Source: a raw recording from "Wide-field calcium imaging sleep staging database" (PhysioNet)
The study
A collection of widefield GCaMP recordings from 12 mice at 16.81 Hz, in 10 s epochs that the authors scored as wake, NREM sleep, REM sleep or artefact.

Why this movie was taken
It is one recording of many in a sleep-staging collection, not chosen for what it shows, so it may be uneventful. This minute was picked to hold a change of state if there was one. The authors' scores are NREM for 0-30 s and REM for 30-60 s; no stimulus is mentioned. The single panel shows live GCaMP calcium signal over the whole dorsal cortex, front apparently up; single cells are not resolved. Mid-grey is baseline, white +1.2%, black -1.2%, with one contrast throughout; outside the brain is black. The whole-brain mean appears to have been removed, so shared slow waves are hidden and regions can look opposed. There are 504 frames over 60 s (about 0.12 s each), each the mean of 2, enlarged 4-fold. Scale, exact mouse line and names of cortical areas are not given.

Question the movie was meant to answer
How is calcium signal distributed across the dorsal cortex over time, and does its pattern, strength or pace differ between the scored sleep states?

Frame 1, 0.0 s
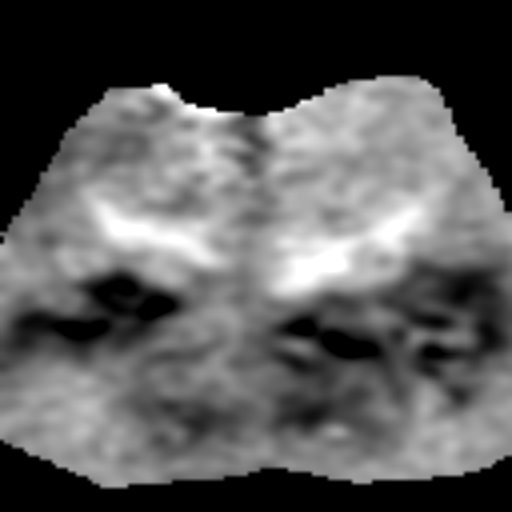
The system is the dorsal cortex of a mouse: two hemispheres meeting at the midline, with motor areas toward the front, somatosensory areas in the middle and to the sides, and visual and retrosplenial areas behind. GCaMP brightens when calcium enters active cells, so each point pools the activity of many cells and their processes, probably mostly excitatory neurons in upper layers. In NREM sleep, cortical neurons are known to alternate between depolarised, firing up states and silent down states, coordinated by corticocortical, callosal and thalamic connections. In REM, cholinergic drive rises and monoaminergic drive falls, usually replacing those slow waves with more desynchronised activity. This recording asks whether the cortical pattern changes across that transition.

The authors score this moment as NREM. Activity is regionally divided: an oblique band in each hemisphere, probably near the motor-somatosensory border, is well above baseline, while patches just behind it, probably somatosensory, are well below. The rough mirror symmetry suggests that callosal links or shared subcortical input engage matching areas together. Both low zones reach the lateral edge, but the right one is larger and comes closer to the midline. Because the whole-brain mean appears to be removed, the low patches may only be less active than the rest. A single frame cannot show slow-wave rhythm or confirm sleep stage.

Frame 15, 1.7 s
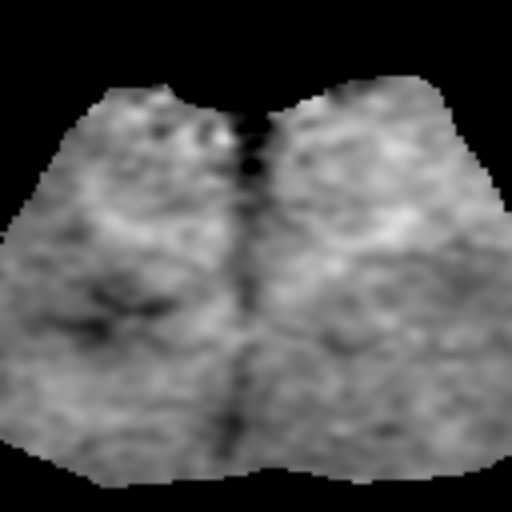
The cortex is losing its strong front-to-back imbalance: activity in the motor-somatosensory bands and in the territory behind them converges toward the common mean over about 1.5 s. Both bands weaken in place rather than travelling, with a brief rebound in the right lateral part near 1.1 s, and the low zones behind them fade, more completely on the right. Such a paired decline would fit a shared NREM up-down fluctuation ending as local populations come back into step, although GCaMP decay and removal of the global mean blur its timing.

The earlier somatosensory reading of the low patches needs caution: they shrink to thin, branching lines, which suggests surface vessels and so a contribution from blood absorption or imperfect haemodynamic correction. The midline, which darkens most at its frontal end, probably overlies the sagittal sinus and may be similarly vascular. A processing transient at the recording's start could also contribute. This remains within scored NREM, so nothing here indicates a state change.

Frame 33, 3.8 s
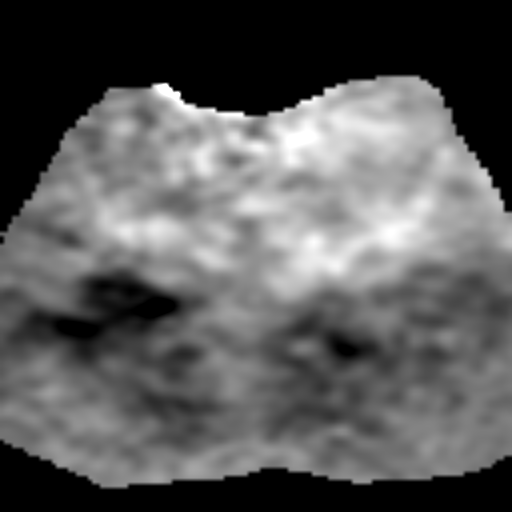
The cortex splits front from back again, after two brief posterior episodes. Near 2.4 s, the posterior cortex of both hemispheres, probably visual, rises together above the mean while the front dims, then falls back by 2.6-2.7 s. Frontal and motor-somatosensory territory recovers by about 3.0 s, but a second posterior pulse at 3.6 s, strongest on the left and only about a quarter of a second long, pulls the balance back. The steep frontal climb to 3.8 s is the rebound from that pulse, as the cortex behind drops. Alternating engagement over a few hundred milliseconds fits NREM up states that recruit regions unevenly or at different times, with callosal and thalamic input probably pairing the hemispheres. With the global mean removed, though, a frontal surge alone would push the back down.

The return of the opening pattern makes a start-up transient a weaker explanation for it. The low zone on the left keeps its branching core but broadens, and a smaller focus deepens on the right, so vessel absorption and reduced local activity may both contribute. The midline loses its dark stripe by about 3.1 s, before the steepest frontal rise. Two posterior pulses about 1.2 s apart do not establish a rhythm.

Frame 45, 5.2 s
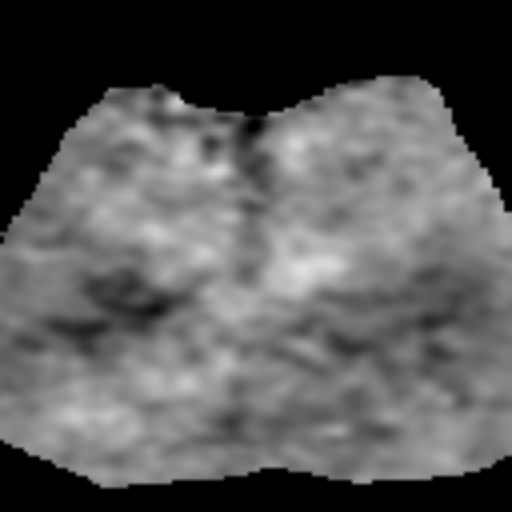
The frontal and motor-somatosensory cortex holds its higher activity until about 4.5 s, then the front-back imbalance breaks up in steps: it weakens at 4.8 s, rebounds at 5.0 s and has largely faded by 5.2 s. At both dips the left posterior cortex, probably visual, rises more than the right. The pulse at 4.8 s follows those at 2.4 and 3.6 s at the same spacing of about 1.2 s, a run that fits NREM populations passing in and out of up states near 1 Hz, although three pulses are a short sample. A medial patch beside the midline also stays active in the right hemisphere at the end. Paired regions are therefore not always recruited equally, despite their callosal links.

The branching low zone on the left and the small focus on the right keep their places as the surrounding cortex brightens, strengthening the vessel reading. The midline stripe re-forms from 4.1 s and is darkest frontally at 5.2 s, as the frontal cortex dims, so contrast with bright neighbours cannot explain it. Sinus blood may contribute; alternatively, weakly labelled midline tissue may mirror a rising, subtracted global signal.

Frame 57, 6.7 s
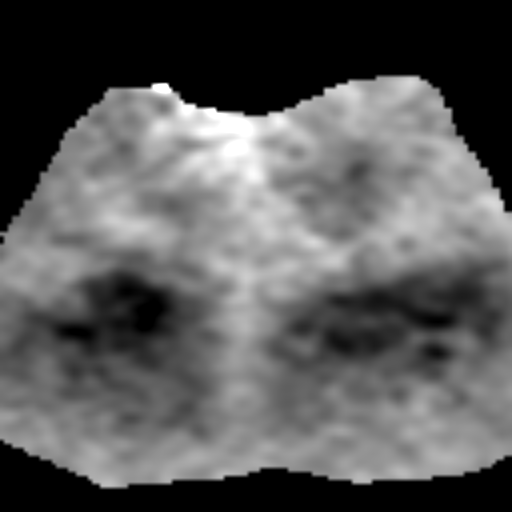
The cortex passes from a brief, left-dominated posterior event into a bilateral imbalance. The left posterior cortex, probably visual, peaks near 5.6 s, about 0.8 s after its previous pulse, and fades within 0.2 s. Its right partner rises at the same moment from well below the mean to slightly above it, reaching a lower peak, so the event is shared across the hemispheres at lower strength, through the callosum or common thalamic input, as a local NREM up state might be. The motor-somatosensory bands then recover, more strongly on the right at 5.7 s. From 6.0 s the cortex behind them falls on both sides, lifts partly toward the posterior edge by 6.4 s, then deepens into broad low zones by 6.7 s. These extend well beyond the branching lines, so vessels alone cannot explain them; populations there have probably gone relatively quiet together.

The midline stripe fades and reverses, ending above the mean along most of its length. This favours weakly labelled tissue mirroring the subtracted mean, now perhaps falling in a widespread down state, over steady sinus absorption. Changing blood volume remains possible, and the strong frontal rise at 6.7 s may partly share that origin.

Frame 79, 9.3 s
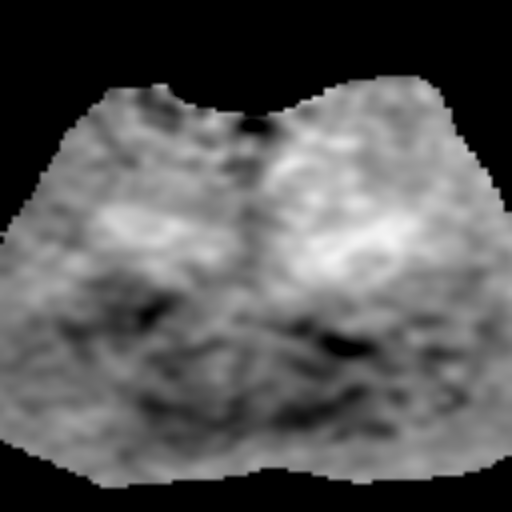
The cortex sustains its imbalance for about 2 s, rather than reversing within a few hundred milliseconds. The low zones behind the motor-somatosensory bands deepen by 7.2 s and stay strong until about 8.5 s, then contract toward their cores, with the right lateral part recovering most. That outlasts a typical NREM down state, so it more likely reflects slower modulation of local firing, repeated down states blurred together, or blood volume.

Meanwhile, the bands strengthen around 8.0-8.5 s, most in the right medial part. By 9.3 s that peak softens as activity broadens forward into right frontal cortex, with no equal rise on the left, so callosal coupling again leaves the hemispheres unequal. Posteromedial cortex, probably retrosplenial and medial visual, stays relatively low.

The frontal midline falls gradually, from above the mean to a deep low. This slow reversal weakens my single-down-state explanation at 6.7 s and leaves sinus blood or slow drift in the subtracted mean as likelier causes.

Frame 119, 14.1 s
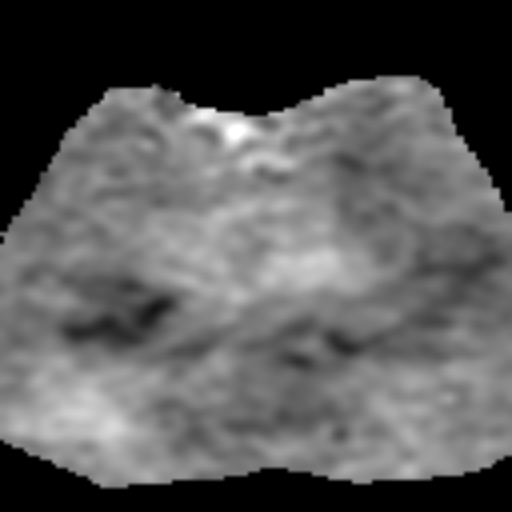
The cortex keeps its sensorimotor bands and low zones for most of this interval, but a run of brief posterior pulses repeatedly interrupts the frontal part, still within scored NREM. Left frontal cortex joins the right by 10.1-10.9 s, so the right-sided lead at 9.3 s was brief, and callosal or shared subcortical input probably links the two. Left posterior cortex, probably visual, then rises for 0.3-0.5 s at 11.6, 12.3, 13.1 and 14.0 s. Frontal activity falls at each pulse and rebounds between them. Spaced about 0.8 s apart, these pulses fit slow-wave up states in NREM, expressed more strongly on the left than the right, though uneven labelling could contribute to that difference.

The low zones are deepest near 11.7-12 s, weaken by 12.5 s, partly return at 13.2 s, and by 14.1 s the right one has shrunk to thin lines. Their persistence through the fast pulses favours slow modulation of local excitability or blood volume over one long down state. The frontal midline swings from low at 12.3 s to high by 13.2 s, much of it within a fraction of a second, which is fast for vessel tone alone; brief movement or the subtracted mean may contribute.

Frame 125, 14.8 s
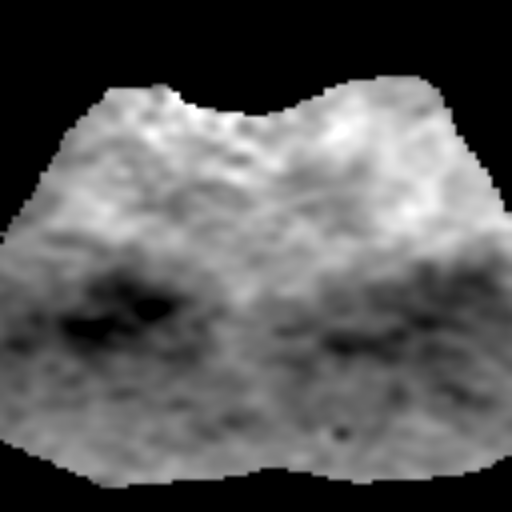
The cortex rebuilds its front-back imbalance within about 0.7 s, so the loosening at 14.1 s was brief. The left posterior event, probably visual, has gone by 14.2 s, while medial cortex behind the sensorimotor territory dips on both sides of the midline until 14.3 s and then partly recovers. From 14.3 s frontal and lateral cortex climbs in both hemispheres, most in right lateral cortex by 14.7-14.8 s, as the low zones behind it broaden and deepen, especially on the far right.

This surge differs from the one at 8.0-8.5 s: right medial frontal cortex now lags behind its lateral neighbours, and the medial patch active at 14.1 s fades. Successive NREM up states may therefore recruit different sensorimotor populations, here perhaps lateral ones serving the face or forelimb. The build-up is fast for blood volume alone, which favours a neuronal contribution. Mean subtraction could still make the posterior fall partly a reflection of the frontal rise.

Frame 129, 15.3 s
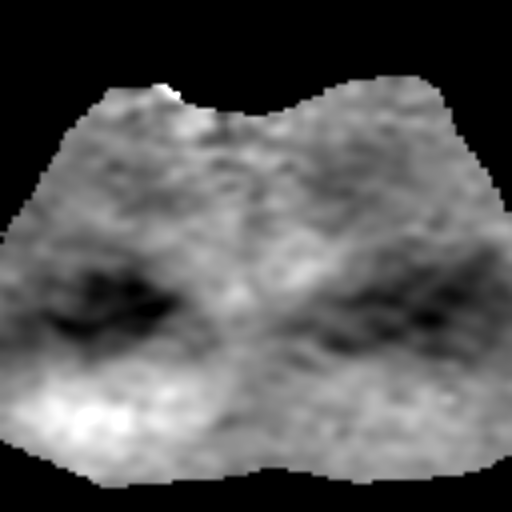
The cortex shifts its strongest activity from front to back within about half a second, still in scored NREM. The frontal and lateral surge subsides first, and the right lateral lead has gone by 15.0 s. Left posterior cortex, probably visual, then begins rising at 15.1 s and climbs sharply by 15.3 s, with a weaker rise on the right. This fits a local NREM up state shared unequally through callosal or thalamic input, although uneven labelling could exaggerate the difference. NREM slow waves often travel front to back, but here the posterior cortex rises in place, with no visible wave crossing the intervening tissue.

That tissue's low zones weaken around 15.0 s, then deepen again on both sides while the front keeps falling. They therefore do not simply mirror frontal activity, as I suggested at 14.8 s; subtraction of a rising mean, relative local quiet and vascular absorption remain possible. Right medial cortex just ahead of them also becomes relatively active.

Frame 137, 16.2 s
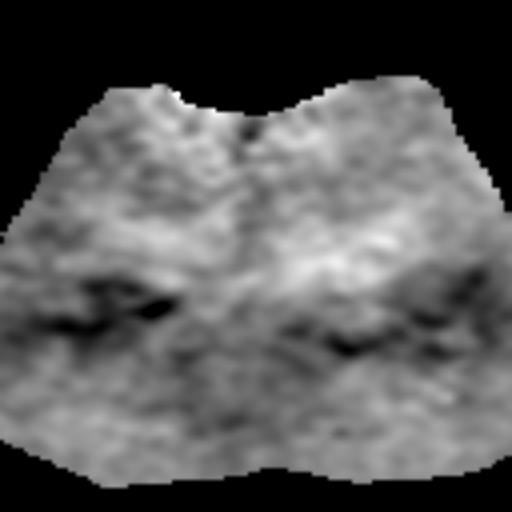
The posterior event, probably visual, ends abruptly: left posterior cortex holds its high activity to 15.4 s and collapses by 15.6 s, after roughly 0.4 s, a plausible duration for a local NREM up state. So sharp a fall is fast for GCaMP decay alone, so a change in the subtracted mean may exaggerate it. A weaker rebound at 15.9 s fades by 16.2 s.

Medial sensorimotor cortex meanwhile stays active on both sides of the midline, peaks with that rebound at 15.9 s, dips at 16.1 s, then recovers more broadly on the right. The low zones behind it deepen at 15.6 and 16.1 s, when the other two regions are weaker. This alternation about every 0.5 s fits delta-range up and down states, perhaps with these zones falling furthest in down states, but two cycles cannot establish a rhythm. By 16.2 s the zones thin to branching lines, again suggesting fixed vessels beneath a faster neuronal fluctuation.

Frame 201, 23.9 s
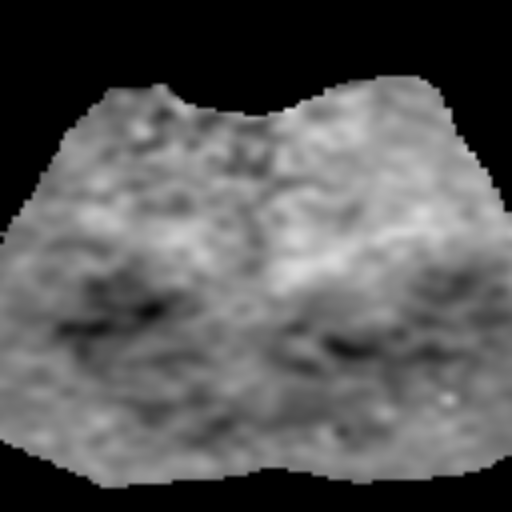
The cortex swings back into its front-back imbalance, but the frontal part breaks down and recovers within it, all in scored NREM. Medial sensorimotor activity has faded by 17.5 s, while the low zones behind it broaden, especially on the left, so they again do not simply mirror the front. By 18.7 s frontal and sensorimotor cortex is active on both sides and the low zones are deepest. From about 19.0 s frontal cortex drops to near the mean while left posterior cortex, probably visual, rises to a peak at 19.4 s. The right sensorimotor band stays high through this, so frontal and sensorimotor populations are not driven as one unit. Frontal activity returns by 20 s and favours the right by 21.4 s.

At 22.5 s the front dims again, the right low zone shrinks towards its branching core, and left posterior cortex rises above the mean while the right only approaches it. That event has faded by 23.6 s, and the right sensorimotor band is high at 23.9 s. Posterior rises at 17.5, 19.4 and 22.5 s are slower-spaced than the earlier pulses, but they come as the front weakens, as local NREM up states in a favoured population would. The seconds-long imbalance probably reflects slow changes in excitability or blood volume.

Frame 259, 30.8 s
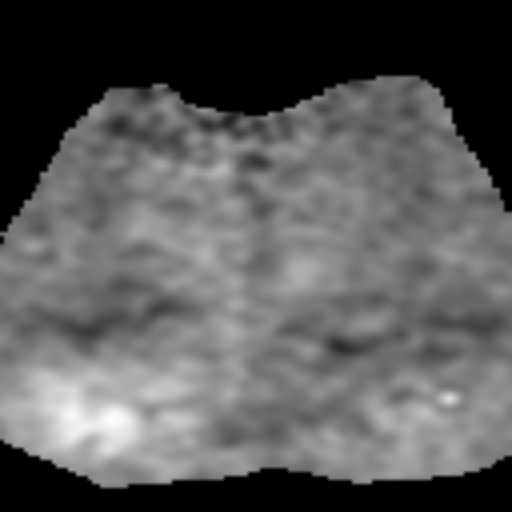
The cortex crosses the scored NREM-to-REM boundary with its strong front-back imbalance still present, then loses it within about 0.3 s to a posterior event. Through the end of scored NREM frontal and sensorimotor cortex is active on both sides, while the low zones behind it keep the same branching, vessel-like lines. Brief, small rises in left posterior cortex, probably visual, recur at 24.7, 26.7 and 27.9 s as frontal cortex dips. Right frontal cortex then surges at 29.3-29.5 s, a posterior pulse interrupts it at 29.8 s, and the front rebounds by 30.1 s. This alternation fits NREM up states moving between territories, with slow excitability or blood-volume change beneath.

From 30.5 to 30.8 s the front and the sensorimotor bands fall to near the mean, the low zones thin to faint lines, and left posterior cortex becomes strongly active, with a weaker rise on the right. Cholinergic drive could be shifting cortical activity as REM begins, but a similar episode at 15.3 s was scored NREM, and 10 s epochs cannot time the switch. The posterior event therefore need not mark the transition; its site may simply be excitable or strongly labelled in both states.

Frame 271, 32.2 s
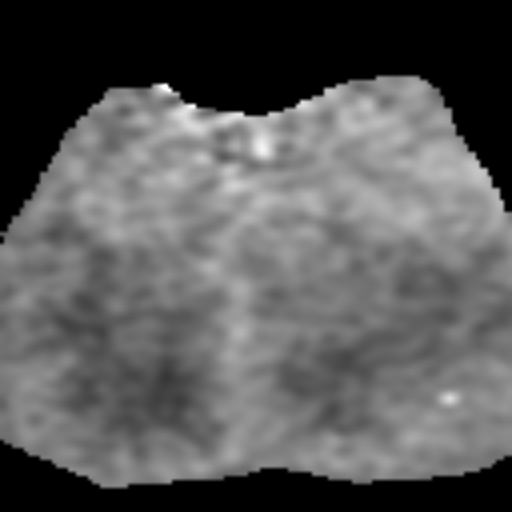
Left posterior cortex, probably visual, ends its active episode and falls below the shared mean, and the cortex settles into the flattest pattern so far, in the first seconds scored REM. The activity spreads toward the midline at 31.0 s, then collapses by 31.3 s as frontal cortex rises modestly on both sides, so it ends much as the NREM-scored event did at 15.6 s. This supports an excitable site common to both scored states.

What follows is different: the sensorimotor bands do not return. They stay within about 0.1% of the mean, and the low zones behind them shrink to a fraction of their depth, a flatness that no full second of scored NREM reached. Relative quiet settles into the formerly active left posterior territory by 31.7 s, eases at 32.0 s, especially on the right, and returns in posteromedial cortex of both hemispheres by 32.2 s. Reduced firing after the event could contribute, though the weak right-sided event makes a similar dip there harder to explain that way. Loss of the strong NREM contrast fits a change of state, with cholinergic drive evening out regional activity, but one second or so is a short sample and mean subtraction hides shared slow waves.

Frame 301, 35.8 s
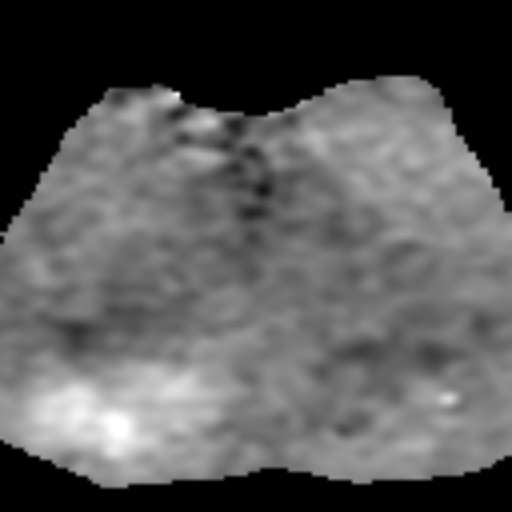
Left posterior cortex, probably visual, becomes active again after the sensorimotor imbalance returns in weaker form, now within scored REM. The posteromedial quiet lifts by 33.4 s as low zones form farther forward, behind the right medial sensorimotor band, which rises above the mean. By 34.0 s these zones deepen along branching, vessel-like lines, more strongly on the left. Left posterior cortex pulses at 34.6 s, but frontal cortex surges on both sides at 34.8 s and reverses it. Only from 35.1 s does the posterior activity hold, reaching a two-focus peak at 35.8 s with little rise on the right.

The fast alternation of front and back therefore outlasts the scored boundary, and neither motif belongs to one state alone, although the bands and low zones are shallower than in NREM. The final episode holds for about 0.8 s, longer than most earlier posterior pulses, and probably reflects sustained or repeated firing in an excitable local population, driven by thalamic or recurrent input that the right hemisphere shares weakly; uneven labelling remains possible. The frontal midline is dark from 34 s and again through the posterior episode, perhaps reflecting slow changes in sinus blood.

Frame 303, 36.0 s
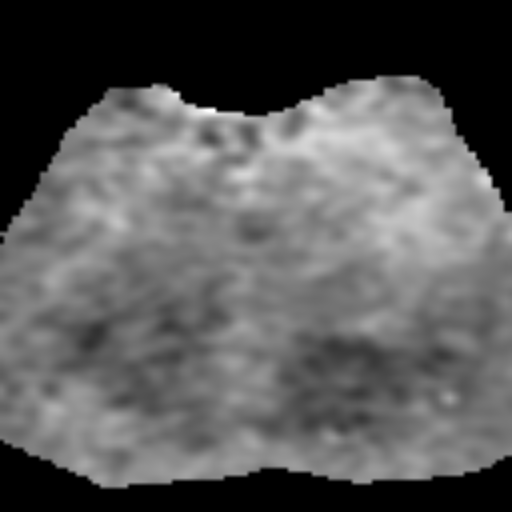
Left posterior cortex, probably visual, ends its event within about 0.25 s, and the balance of activity swings forward, still in scored REM. The medial extension fades first, leaving a weaker lateral core at 35.9 s that is only slightly above the mean by 36.0 s. Local firing has probably stopped together, though such a steep fall is fast for GCaMP decay and a rising subtracted mean could exaggerate it.

Right posteromedial cortex begins dipping at 35.9 s and becomes the deepest, broadest low zone by 36.0 s, while the left dips less and right frontal and sensorimotor cortex climbs. Because the right hemisphere had no matching event, its quiet is unlikely to be local fatigue after firing; withdrawn thalamic drive or callosally recruited inhibition is possible, as is partial reflection of the frontal rise. The frontal midline clears just as quickly, which weakens my slow sinus-blood explanation at 35.8 s; brief movement or correction error is now also plausible.

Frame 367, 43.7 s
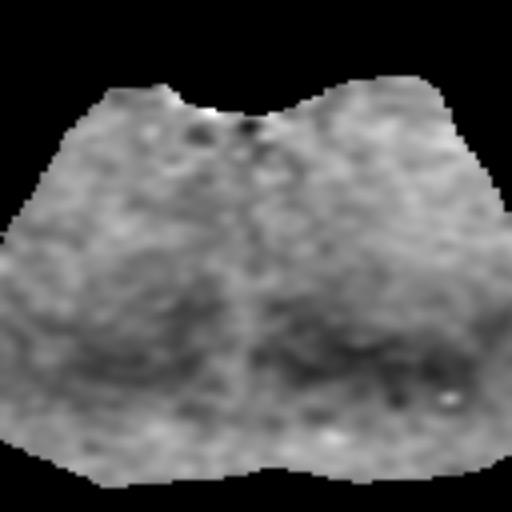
The cortex rebuilds its front-back imbalance to a strength close to NREM, now well inside scored REM, then relaxes it. Low zones behind the sensorimotor bands form on both sides by 37.3 s, while right medial frontal cortex is still weak, so they again precede the main frontal rise. The bands are strong by 38.5 s and still strong at 39.8 s, most in right medial sensorimotor cortex, as the low zones sharpen into dark, branching lines. The left low zone stays shallower than at its NREM depths. Most of this contrast is gone by 41.2 s.

Slow changes in local excitability could drive this bout of about 4 s, but arterioles in mice are known to dilate slowly over tens of seconds of REM (PMC7758068), so blood absorption may deepen the branches. Left posterior cortex, probably visual, rises modestly at 42.3 s, and by 43.7 s milder, smoother low zones return, the left one now lying behind its NREM site. That backward shift favours changing tissue activity or blood volume over one fixed vessel pattern. The imbalance is thus not exclusive to NREM, but in scored REM it has so far come as a weak return and one strong bout, with flatter intervals between, rather than as the standing pattern.

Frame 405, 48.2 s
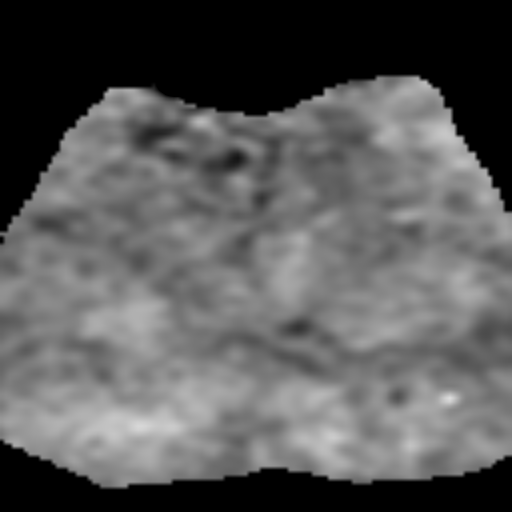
The cortex lets its weak front-back imbalance dissolve and begins to favour posterior areas, in scored REM. The low zones deepen mildly on both sides by 45.2 s while frontal cortex is active, most on the right. Activity then leaves the front: by 46.6 s frontal cortex is near the mean, and by 48 s it is slightly below. A patch in the left hemisphere rises above the mean from about 46 s in the very territory, probably somatosensory, that was deepest through NREM, while the low zone there now lies behind it. On the right, cortex in front of and lateral to the low zone is also active. Local populations there have probably gained drive, although a reversed blood-volume signal could contribute.

The left low zone shrinks before the right, whose branching lines stay deep until 47.5 s and are faint by 48.2 s. Left posterior cortex, probably visual, rises above the mean from about 47 s and does not collapse within half a second, unlike the NREM pulses. The right posterior cortex and retrosplenial territory beside the midline also come up by 48.2 s, more weakly. Slower and more bilateral engagement suggests a sustained drive, such as thalamic or cholinergic input, rather than a single up state.

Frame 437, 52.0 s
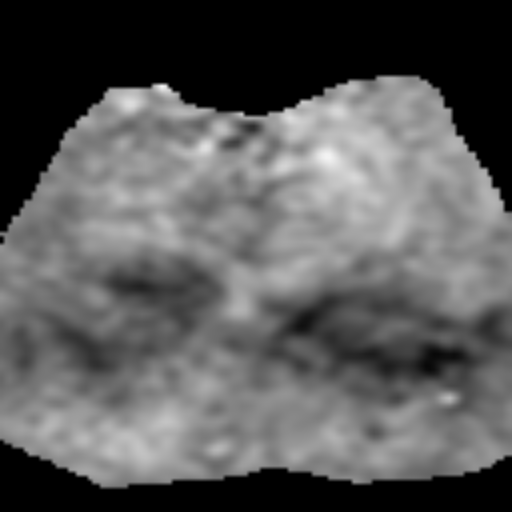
The cortex holds posterior and retrosplenial activity above the mean throughout this interval, still in scored REM, while the territory ahead of it swings from relative activity to relative quiet. Left posterior cortex, probably visual, stays near 0.25% above the mean with only shallow dips, and cortex on both sides of the posterior midline climbs to a similar level. Earlier pulses there lasted about half a second; this has lasted some 5 s, as steady REM drive might.

The patches active on both sides at 48.8 s, one of them over the left NREM low zone, give way in turn. The right side sinks first, laterally by 49.5 s and broadly by 50.7 s, while the left focus stays active at 50.1 s and becomes a low zone by 52.0 s. Local populations are probably losing drive at different times, despite callosal links. The right low zone starts while sensorimotor cortex is itself dim and is deep at 51.4 s, before the strong right frontal rise at 52.0 s, so frontal activity alone cannot create it. The new left lines do not retrace the NREM ones, so a single fixed vessel pattern cannot explain them. The midline between the low zones stays above the mean.

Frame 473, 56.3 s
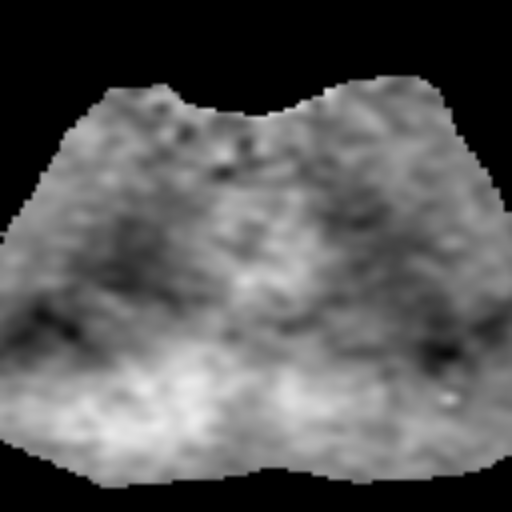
The cortex deepens its posterior, medial pattern, still in scored REM, with both sensorimotor territories relatively quiet. Right frontal cortex loses its lead by 52.7 s, then oblique zones in both hemispheres sink below the mean by 54.2 s while cortex beside the midline stays active. The bands recover by 54.9 s, then sink again from 55.6 s, on the right first. Posterior cortex, probably visual and retrosplenial, was already above the mean and brightens to its strongest by 56.3 s, on both sides though still more on the left laterally.

Other cortex-wide imaging in mice finds retrosplenial and visual cortex more active and motor cortex suppressed in REM, with occipital activity following pontine waves (PMC9653484), so shared brainstem, thalamic or cholinergic drive could be engaging these areas here. Posterior activity has now lasted about 9 s, which makes it a standing feature of this part of REM rather than a passing event. Because it predates the sinking of the bands, their quiet could partly reflect subtraction of the posterior rise, but the low foci also have their own timing. The deepest lateral foci persist as the medial ones fade, so vessels or blood volume may contribute there.

